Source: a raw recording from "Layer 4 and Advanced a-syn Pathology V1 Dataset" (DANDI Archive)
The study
Alpha-synuclein preformed fibrils, which seed Lewy-like aggregates, were injected into mouse primary visual cortex (V1), and neuronal calcium was imaged there in vivo: layer 4 at 3-6 months after injection, and another mouse line at a later stage.

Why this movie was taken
One of many runs collected to follow V1 activity after injection. It is a spontaneous activity run in live Scnn1a-Cre:GCaMP8s mouse 1778 at 4 months; the file does not say whether this mouse got fibrils or was a control. Two-photon imaging of GCaMP8s, a calcium indicator mainly in layer 4 excitatory neurons, brighter when they fire; it does not label aggregates. Left: fluorescence, fixed contrast. Right: same field, rise above each pixel's 30th percentile in this clip (dF/F), black 0% to white +114%; fine speckle is noise, embossed edges are tissue motion. Excerpt of 59.6 s (raw frames 1620-2219 of 3000, imaged at 10 Hz), 150 frames, 4 raw frames averaged into each, so about 0.4 s apart; brief events are blurred. Frames rigidly aligned and smoothed; bleaching not corrected. Depth and scale not recorded; picture may be rotated or mirrored. Nobody chose the clip for its content.

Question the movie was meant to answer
What spontaneous calcium activity, if any, do the labelled V1 neurons show, where in the field, when, and is any of it shared between cells?

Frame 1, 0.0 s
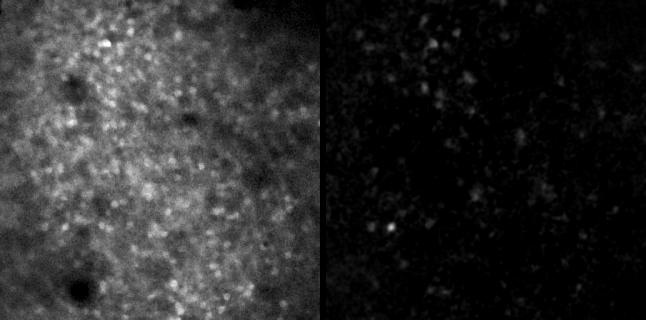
The system is the layer 4 network of mouse V1, where small, densely packed excitatory neurons receive visual input from the thalamus and excite one another, under the control of inhibitory cells that are mostly unlabelled here. When a neuron fires, voltage-gated calcium channels open and calcium binds GCaMP8s. The fluorescence then decays as calcium is cleared and the indicator releases it, so each transient marks a spike or burst. Labelled cell bodies crowd the field within a hazy neuropil of dendrites and axons, and the round dark gaps are probably blood vessels, which carry no indicator.

The run asks what this circuit does spontaneously. In other work, alpha-synuclein aggregates disturb synaptic function, but this mouse's treatment is unknown and aggregates are not visible, so no effect of pathology can be read here.

At this moment the network is mostly near its baseline, with sparse activity. One soma near the largest vessel stands out clearly in dF/F, probably having just fired, while a loose group of cells in the densely labelled upper region is modestly raised. Broader, fainter patches may be neuropil or out-of-focus cells. The neuron brightest in raw fluorescence is only moderately above its own baseline, so resting brightness, partly set by indicator expression, is a poor guide to firing. One frame cannot show whether the raised cells share an event.

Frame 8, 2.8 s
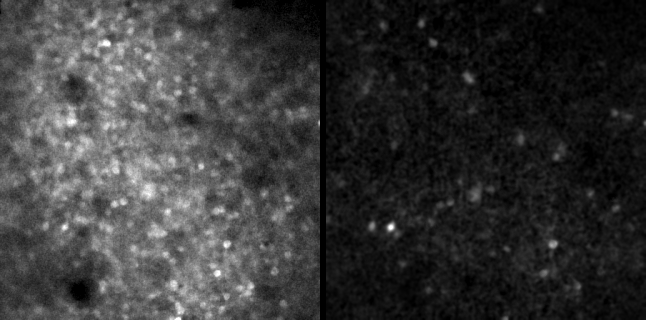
Individual layer 4 neurons fire at different times, with no sign yet of a shared burst among cell bodies. The upper neuron that is brightest at rest jumps by 0.4 s, then fades over about 2 s, probably a short burst followed by calcium clearance. As it fades, two somata in the lower part of the field, across from the largest vessel, become active. One is up by 1.6 s and roughly holds, while its neighbour climbs more slowly and is the stronger by 2.8 s. This staggered order could reflect local excitation or separate inputs; one sequence cannot tell.

The soma near the largest vessel stays high throughout, so I would revise "just fired": GCaMP8s decays faster than this after single spikes, suggesting continued firing or a persistently raised calcium level.

At 2.8 s the labelled tissue between the somata brightens by about 10% across the field. The tissue keeps its position and its fine structure as it does so, which makes summed calcium in many dendrites and axons more likely than a focus shift, but so far it has appeared in only one frame.

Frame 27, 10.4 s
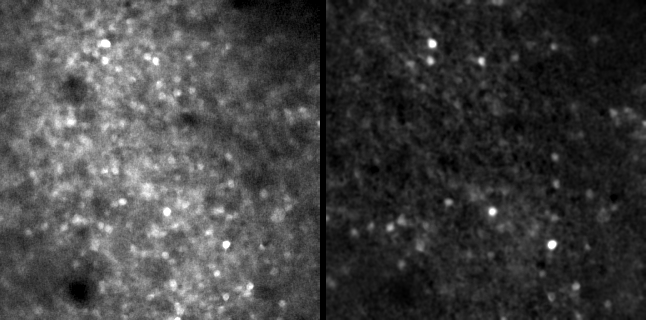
Layer 4 activity is still carried by a small set of scattered neurons, but several now stay raised for seconds. The upper neuron, which had faded, is active again by 3.2 s and remains high to 10.4 s. Of the lower pair, one peaks near 5.2 s and has lost most of its signal by 10.4 s, while its neighbour is already strong by 6.4 s and stays near the top of the range. Two more central somata rise from about 5 s; the one nearer the largest vessel peaks near 9.2 s, the other at 10.4 s. Rises this slow probably reflect repeated spikes adding calcium faster than it is cleared. The soma near the largest vessel has gradually declined, so its raised calcium was not permanent.

Two further cells near the upper neuron come up together between 9.6 and 10.0 s and hold, a possible local co-activation, but one coincidence could be chance.

The field-wide rise at 2.8 s is gone by 4.0 s, then returns as pulses at 5.2, 7.2 to 7.6 and 10.0 to 10.4 s, each roughly 8 to 13% above the troughs. The tissue moves by no more than about a pixel, so these pulses are probably neuropil activity driven by shared input. In layer 2/3 of mouse V1, too, neuropil calcium is coherent over at least 200 um while cell bodies are only weakly correlated [PMC5519560].

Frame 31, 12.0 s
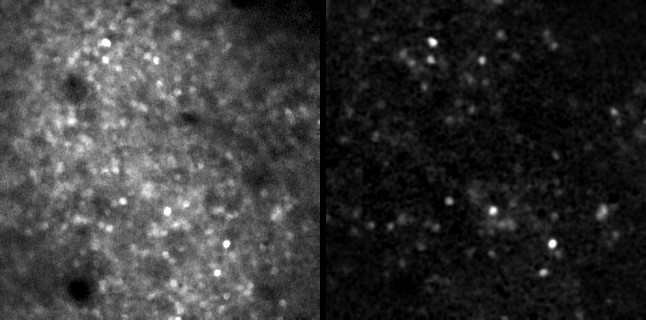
Sustained firing in a few layer 4 neurons now overlaps with new, staggered recruitment elsewhere. The upper neuron, the central soma and the stronger cell of the lower pair stay high throughout, probably because repeated spikes keep replacing the calcium being cleared. Beside the lower cell, a neuron that appears to be its faded partner rises again at 11.6 s and is brighter at 12.0 s. Its neighbour does not change with it, so a simple two-cell burst is unlikely.

Near the field edge, a compact patch climbs from 11.2 to 11.6 s and holds, and a softer patch beside the central soma strengthens over the same period. These may be small groups of cells or local neuropil sharing input, but their outlines are too blurred to tell.

The two cells near the upper neuron remain raised, so their rise was not flicker, though shared drive is still unproven. Several weaker cells near the largest vessel fade, part of which may reflect the field-wide dimming at 12.0 s.

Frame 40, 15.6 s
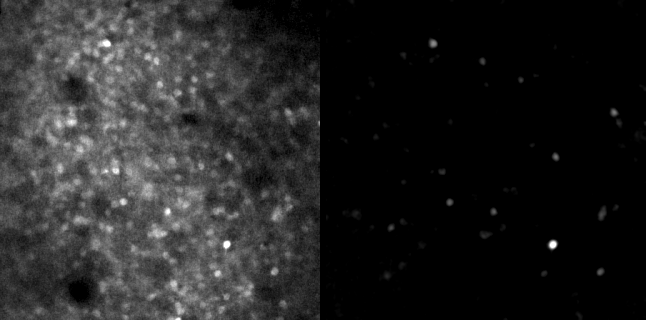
Activity in layer 4 shifts from one small set of neurons to another, while one cell keeps going. The stronger neuron of the lower pair stays high throughout, so it is probably still firing repeatedly. Its neighbour holds at about half that level until 14 s and then weakens, which again separates the two. The central soma loses nearly half its signal by 13.2 s and the upper neuron declines more slowly, as expected if firing slows and calcium is cleared.

Meanwhile a neuron near the lower edge rises from 12.8 s, peaks near 13.6 s and then weakens, probably a burst. Two adjacent cells in the upper central region are up together at 13.6 s; one fades sooner. A lone soma on the side away from the largest vessel climbs by 13.2 s and stays raised. These near-coincident onsets permit shared input but do not prove it.

Of the two cells near the upper neuron, one fades first, weakening the case for common drive. Between 14.8 and 15.6 s the whole labelled tissue dims by about 16% while staying in register. That is probably a shared fall in neuropil calcium, a brief lull in the input common to the field, though a change in light level would look similar; it also deepens the apparent loss in single cells.

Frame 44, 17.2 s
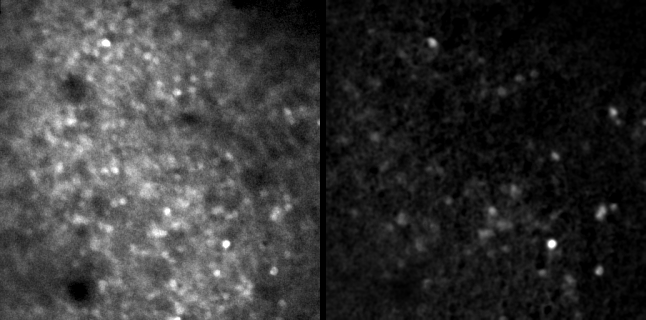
Activity strengthens in two local places in layer 4, and then across the whole labelled tissue. Beside the central soma, a soft patch brightens by 16.0 s, while the surrounding haze is still low, and it persists, so it probably reflects real activity in a small group of cells or their neuropil. The compact patch near the field edge, beyond the lower pair, climbs from 16.4 to 16.8 s and holds. The stronger lower neuron stays high, consistent with continued firing, while a soma between the central cell and the largest vessel fades, so activity is not rising everywhere.

From 16.0 to 17.2 s the haze climbs by about 23%, and many weak somata come up with it. The tissue hardly moves over these frames and its fine structure is unchanged, so brain motion is a poor explanation. Shared input to V1, for example with a change in arousal, is more likely, although an illumination change cannot be ruled out in one channel. It is a broad co-increase in neuropil rather than a synchronous burst of cell bodies.

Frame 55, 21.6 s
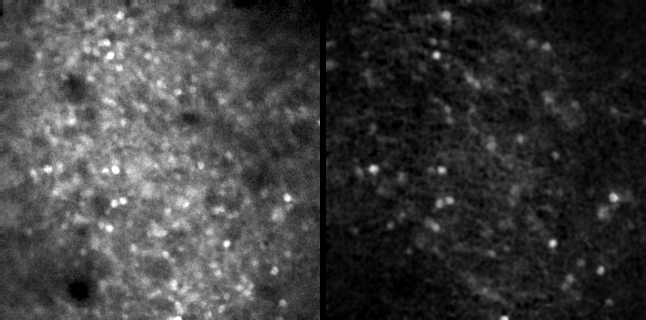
Activity in layer 4 passes to new local groups as long-active cells weaken. The broad rise at 17.2 s subsides by 18.0 s. The neuron near the lower edge that burst at 13.6 s fires again, peaking at 18.0 s and then decaying over about 2 s. The soft patch beside the central soma resolves into a compact, soma-like spot, which then fades.

Between 19.2 and 20.0 s, as neuropil brightens most in the lower half of the field, two adjacent somata, a third just beyond them and a cell nearer the largest vessel all strengthen, and they remain raised at 21.6 s. This is a good candidate for shared local activity, probably through common input or mutual excitation. Then, between 21.2 and 21.6 s, two somata on opposite sides of the field switch on together, one near the vessel-side edge and one near the far edge. Direct local excitation is unlikely over that distance, so common input or chance is the better reading.

Over the same period the strong lower neuron finally declines, and the upper neuron gives way to its immediate neighbour. Slowing spiking and calcium clearance could explain the losses. However, the tissue moves by about three pixels from 20.4 s, so some of the handover could come from a focus change.

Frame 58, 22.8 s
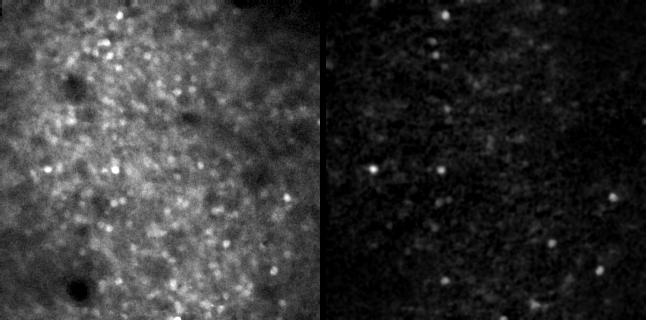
Layer 4 returns to sparse firing as the recent local group comes apart. The two adjacent somata that rose together ease slightly to 22.4 s and then both lose most of their signal by 22.8 s, as expected if a drive they shared had ended and calcium was being cleared. A neuron above them strengthens to 22.4 s as they weaken, so the larger group does not act as a unit.

The newly active vessel-side soma is now the brightest in dF/F, close to double its baseline at 21.6 to 22.4 s, and it weakens only at 22.8 s. Close to the largest vessel, another soma appears at 22.4 s and holds, a fast onset that suggests a new burst. The topmost bright neuron rises by 22.0 s and eases by 22.8 s, while the far edge soma weakens more slowly.

The haze falls by only about 5% over this interval, but the tissue is displaced by up to four pixels at 22.4 s. Large rises in single cells are therefore probably firing, whereas many of the weaker changes may partly reflect focus.

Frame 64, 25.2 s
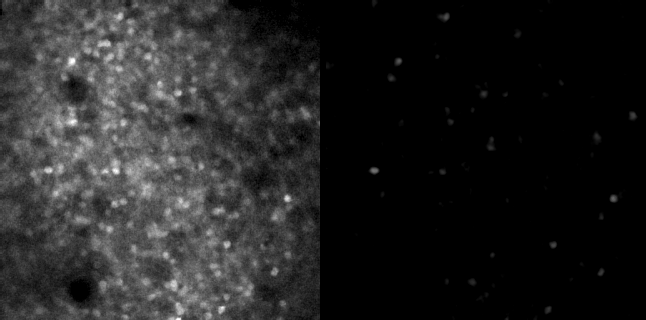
Layer 4 produces a brief, scattered activation, then a broader rise that is harder to assign to firing. At 23.2 s a soma in the upper central region doubles its signal, while a cell touching the central bright soma and two or three cells beyond it also come up. Two of those, in the central-lower field, peak together with the first at 23.2 to 23.6 s. All three then decline over about a second, consistent with short bursts and calcium clearance; the near-coincident onsets allow shared input. The soma close to the largest vessel also fades by 24.0 s.

At 24.0 s a different set of weak somata appears together on the side away from that vessel, within a regional patch of haze that subsides by 24.8 s. Common input is possible, but the tissue slides back by about two pixels in the same frame, so a small focus shift could contribute.

By 24.8 s a neuron beside the upper vessel brightens in raw fluorescence and remains distinct at 25.2 s, probably a new burst. At 25.2 s the whole tissue dims by about 13% within 0.4 s, with no further movement. This is probably the start of a shared lull in neuropil activity; the soma toward the field edge remains raised.

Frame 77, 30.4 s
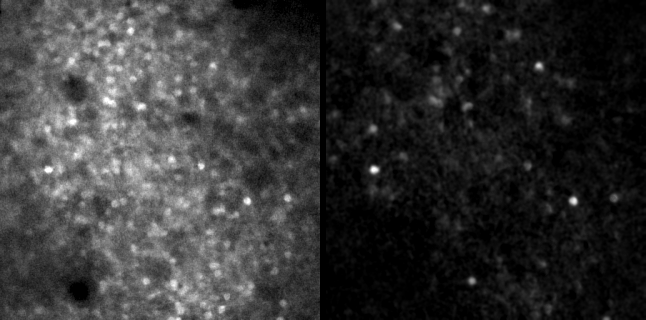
Layer 4 falls into a deep lull, leaves it abruptly, and then recruits a new, widely separated set of neurons. From 25.2 s the labelled tissue dims by about a fifth, reaching its lowest level of the run so far at 27.2 s, and nearly every cell weakens with it. At 27.6 s it rebounds by about 25% within 0.4 s, everywhere in the field, with no tissue movement and the same fine structure. A rise this fast and in register is not explained by motion; it is probably a synchronous return of input to the neuropil, although a jump in light level cannot be excluded in a single channel.

With that rebound a soma in the lower field, roughly level with the largest vessel, switches on; it holds to 29.6 s and weakens by 30.4 s, probably a burst. A neuron on the vessel side climbs steadily instead, as does one in the upper field, suggesting repeated firing. Their overlapping rises permit shared drive, but their time courses differ.

A soma inward of the edge cell climbs from 29.2 s and is strong by 30.4 s. The haze grows again at 30.4 s while the tissue stays still, so this broader increase is probably neuropil activity too.

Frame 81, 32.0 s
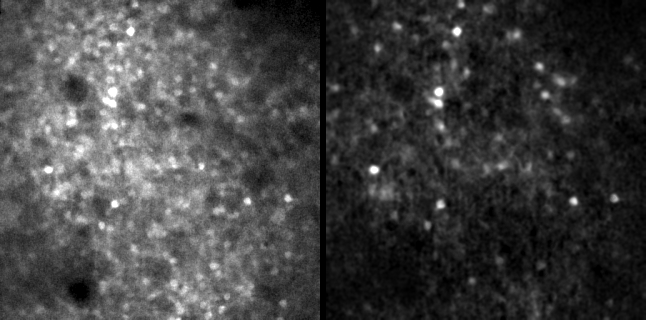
Layer 4 recruits a column of neighbouring neurons near the upper vessel almost at once, as part of a wider step in activity. One cell jumps by 30.8 s and stays high. The cell touching it is weaker then, reaches a strong signal by 31.2 s and also holds, while a third just below rises more modestly over the same frames. Both bright somata stand out in raw fluorescence and persist at 31.2 s when the haze dips. Common input or mutual excitation could link them; the second cell's lag may only reflect weaker firing, and stray light from its neighbour may add a little.

Several cells elsewhere step up in the same 0.8 s, including one near the upper edge that climbs to 32.0 s and a central-lower pair that emerges at 30.8 to 31.2 s, one growing steadily. Onsets this widely spread favour input shared across the field over purely local excitation. The soma inward of the edge cell stays strong to 32.0 s as the edge cell strengthens.

The haze reaches a new high at 32.0 s, and many weak cells rise with it. The tissue has not moved since the lull, so motion does not account for it; neuropil activity is the likelier source.

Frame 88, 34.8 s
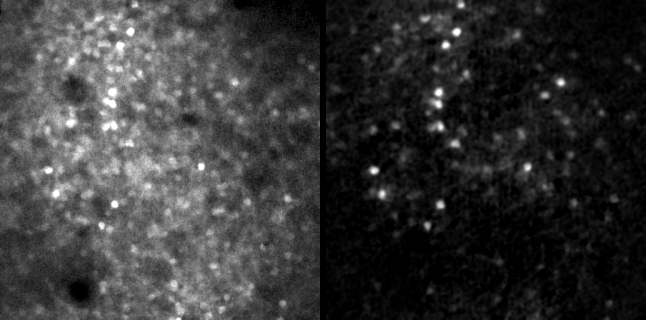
Layer 4 activity spreads into more neurons around the co-active pair near the upper vessel, but one at a time. The two touching cells stay high and ease only slightly by 34.8 s, suggesting continued firing. Just below them, the third cell strengthens and a neighbour has joined it by 33.6 s; a further soma beyond climbs gradually from 32.4 to 34.4 s. This staggered recruitment could reflect local excitation or shared thalamic drive, though separate bursts remain possible.

Other sites start independently. A soft patch level with the central field, on the vessel side just below the long-active soma there, condenses into a bright soma by 33.6 s, while a lone cell across the field rises from 32.8 s and holds. Farther up on that side, another neuron about doubles its fluorescence by 33.6 s. Beside the topmost bright neuron, a soma climbs from 34.0 to 34.8 s while that neuron stays near its maximum.

Two somata toward the opposite edge fade by 32.8 s, probably as calcium clears. The haze dips after 32.0 s and returns by 33.6 to 34.0 s, while these bright cells hold through both, so their signals are unlikely to be haze.

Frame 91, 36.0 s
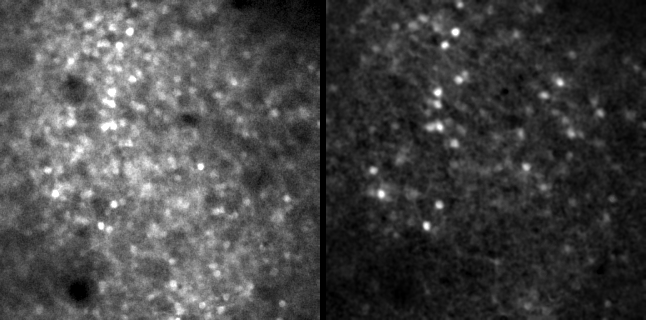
Layer 4 keeps most of its active set but shifts the balance between close neighbours, so nearby cells are not locked together. The first cell of the co-active pair near the upper vessel stays strong while the second eases. Just below them, the two-cell cluster persists, and its weaker member strengthens to 35.6 s. The soma beyond it holds until 35.6 s, then drops by 36.0 s, probably as firing slows and calcium clears.

Three other neighbouring pairs diverge. In the central-lower pair, one cell holds while the other climbs past it. On the vessel side, the soma that has been active longest fades, while the recently condensed one just below it stays high. Farther up, a new soma emerges at 35.6 s beside a weaker active cell and overtakes it by 36.0 s, probably a fresh burst. Separate inputs or local inhibition could produce such divergence.

The neuropil reaches its highest level yet at 36.0 s, with the tissue within a pixel of its earlier position, and more somata are raised together than at any earlier time. Two weak somata brightening across the field at 36.0 s are only tentative recruits within that rise.

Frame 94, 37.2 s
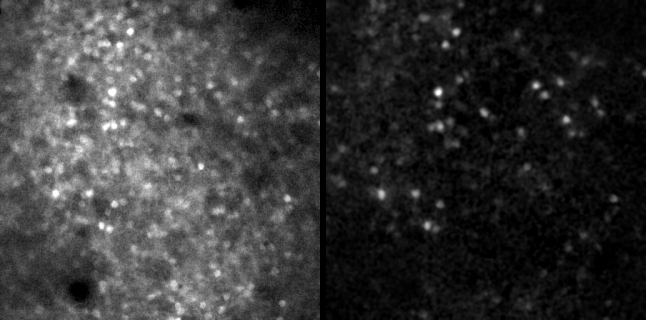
Layer 4 recruits several new neurons within about a second, while many long-active ones weaken. Next to the small central vessel, a soma emerges at 36.4 s and strengthens to 37.2 s. Across the field, on the side away from the upper vessel, another rises over the same period beside an already active neighbour and overtakes it, while a third cell close by fades. Just beyond them, a soma brightens by 36.8 s and is strong at 37.2 s as the cell below it weakens. On the largest vessel's side, one more cell comes up at 36.4 s and holds. The haze falls during these rises, so they are probably real bursts. Near-coincident onsets at separate sites permit shared drive, but neighbours moving in opposite directions argue against a uniform local wave.

In the co-active pair near the upper vessel, the first neuron stays strong and the second fades, so their coupling was temporary. Calcium clearance could explain the other declines, but the field-wide dimming at 37.2 s exaggerates them.

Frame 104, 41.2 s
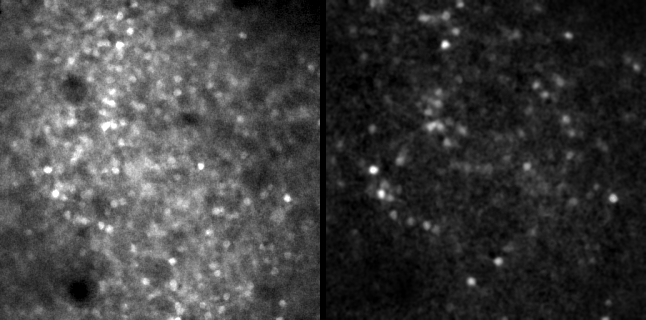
Layer 4 hands activity from the cells recruited at 37.2 s to another scattered set, several of which are earlier cells firing again. The lone cell across the field that rose at 32.8 s, low at 37.2 s, is bright by 38.0 s, peaks near 38.4 s, falls to about half by 39.2 s and then holds, as expected for a burst followed by weaker continued firing. The soma beside the small central vessel and the persistent cell of the former co-active pair fade.

On the vessel side, the long-active soma that had faded by 37.6 s climbs again from 38.0 to 38.8 s and stays strong, suggesting renewed, repeated firing. The cell below it, the one that condensed at 33.6 s, weakens and then recovers by 41.2 s, so the two share a neighbourhood but not a rhythm. The lower-field neuron that burst at 28.0 s is on again by 38.8 s and the far edge cell stays raised; both stand out while the haze is low.

From 40.8 s a second lower-field soma appears, and at 41.2 s a cluster below the former pair brightens together. The haze returns at the same time with no tissue movement, so the cluster's rise probably belongs to a wider increase in activity.

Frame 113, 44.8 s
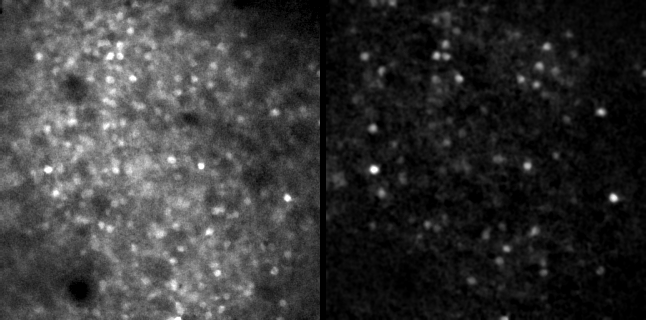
Layer 4 exchanges one local group for another, with the tightest cluster of onsets in the run so far. The cluster below the former co-active pair stays bright at 41.6 s, so its rise was not just one frame of haze. Its cells then fade together through 43.2 s, consistent with an ended shared drive and calcium clearance, though the haze falls too.

As the topmost bright neuron weakens, two touching somata just below it emerge faintly at 43.6 s, are clear by 44.0 s and remain so at 44.8 s, along with another soma farther down. A looser group on the side away from the upper vessel strengthens over the same second, and the neuropil rises with them. About ten cells start within two frames, slightly more than chance alignment of their separate episodes would give. The tissue moves by only about a pixel at 44.0 s and these cells still stand out at 44.8 s with lower haze, so shared input is the likeliest explanation, though not proved.

On the vessel side, one neuron stays strong while the cell below it fades, and a new soma brightens above them. Toward the far edge, a neuron switches on by 42.4 s and holds, while the edge cell dips and recovers by 44.0 s, probably renewed firing.

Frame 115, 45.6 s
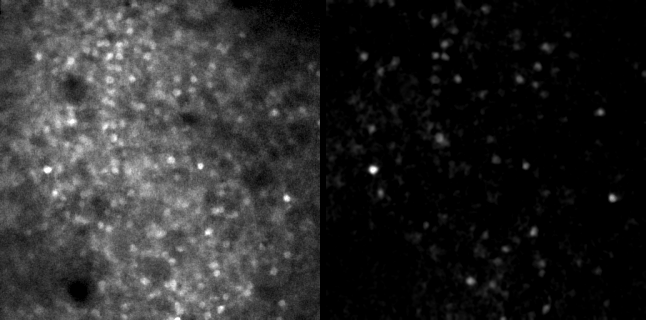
Layer 4 activity thins while two neurons come up at separate sites. In the lower field, roughly level with the largest vessel, the soma that was active near 39 to 41 s brightens again by 45.2 s and stays up, probably a small burst. Between the upper vessel and the field centre, a diffuse patch appears at 45.2 s and condenses into a soma-like spot by 45.6 s. That could be one cell rising out of locally active neuropil, or a slightly out-of-focus cell moving into the plane. Both stand out as the haze falls, so a general brightening does not explain them.

The two touching upper somata and the looser group across from them fade together but stay visible. The touching pair also loses about 40 to 50% of its contrast against the surrounding tissue in 0.8 s, so the field-wide dimming does not explain all of it; a drive they shared has probably ended, and calcium is being cleared. The strong vessel-side neuron barely changes, suggesting continued firing, while the far edge cell weakens.

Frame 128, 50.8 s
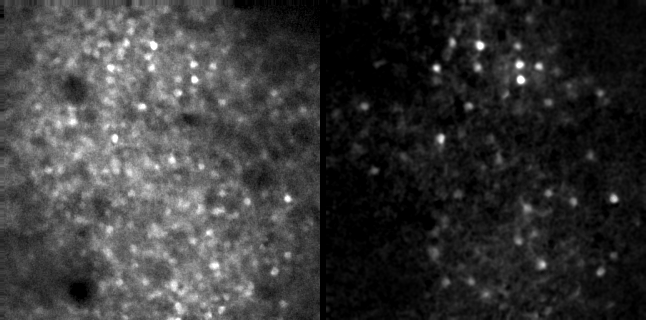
Layer 4 passes through a second deep lull and comes out of it into a strong clustered activation. From 44.8 to 46.4 s the labelled tissue dims by about a quarter, in register, and most cells fade with it; their contrast against the surroundings drops too. It rises briefly at 47.2 s, sinks again, and recovers by about 16% in one step at 48.8 s. Sudden rises followed by slower falls, without movement, look more like calcium than motion, so this is probably a network-wide pause in neuropil and weak somatic activity, although a light-level change cannot be excluded. The vessel-side neuron outlasts the start of the lull and then weakens steadily, so its long bout of firing has probably ended.

Several somata return with the recovery at 48.8 to 49.2 s. Above the small central vessel, three close neighbours build up in a staggered way: one leads at 49.6 to 50.0 s, and a second catches up by 50.4 to 50.8 s. Another neuron nearer the upper edge strengthens over the same second, and the far edge cell recovers by 50.0 s. Shared input or local excitation is plausible. The tissue shifts by about five pixels at 50.8 s, but these compact somata already stood out.

The patch that condensed at 45.6 s returns as a bright soma at 50.8 s, supporting a real neuron there.

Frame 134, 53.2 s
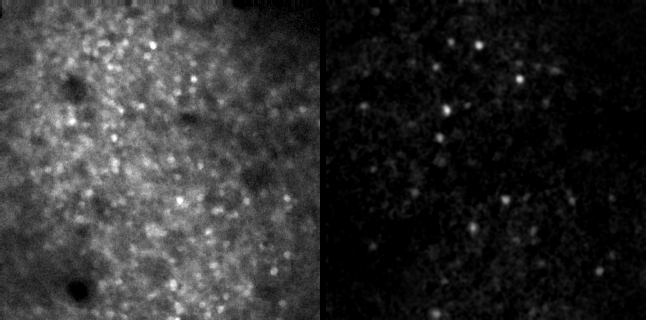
The upper-field activation in layer 4 winds down one cell at a time, while new neurons begin firing elsewhere. Above the small central vessel, two of the three close neighbours fade from about 51.6 s, but the third stays strong to 52.8 s and is still clear at 53.2 s. Their build-up overlapped, yet their outlasting activity differs, so any shared drive did not impose a common duration.

The soma between the upper vessel and the field centre holds to 52.0 s, then declines. As it does, a cell just above it emerges at 52.4 s, is bright by 52.8 s and holds. This resembles a local handover, but independent bursts would look the same. A neuron at the lower edge switches on within a single frame at 52.4 s, probably a burst.

At 53.2 s two somata in the central-lower field come up together, one also bright in raw fluorescence, while the tissue around them dims. These two, and the cell that emerged at 52.4 s, are the three that flared together at 23.2 s, so they may belong to a group that is recruited repeatedly. Both events fall while the displaced tissue is sliding back, by up to about four pixels, so a focus change may help reveal them. They stayed dim at 52.0 s with a similar displacement, which favours firing.

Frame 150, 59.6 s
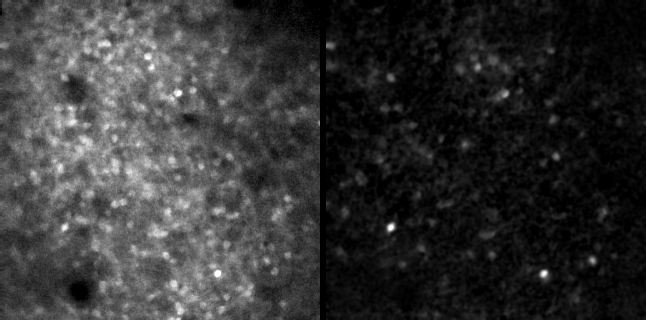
Layer 4 fires one brief scattered burst, sinks into another lull and ends with a few strong, widely separated neurons. At 54.0 s at least five somata jump together in one frame: the far edge cell, the lower-edge neuron below it, two cells on the vessel side of the central-lower field and one near the top. The haze hardly changes, so this is somatic firing, perhaps from shared input, and most of it decays over about a second. From 54.0 to 56.8 s the tissue dims by about 16% and nearly all cells fade, probably a third shared pause; it rebounds by about 20% in one frame at 57.2 s with little movement.

The soma near the largest vessel that was active at the start, faint at 56.4 s, is bright by 57.6 s and still strong at 59.6 s. The weaker cell of the original lower pair jumps by 58.4 s and holds. Both stand out in raw fluorescence, suggesting continued firing. Beside the fading lower-edge neuron, a neighbour flares at 58.4 s and then weakens. Two adjacent somata above the small central vessel brighten by 58.4 s, one dominating later, though streaking blurs them.

Over the whole clip, strong firing is sparse and rotates among cells, while the neuropil and many weak somata rise and fall together across the field.

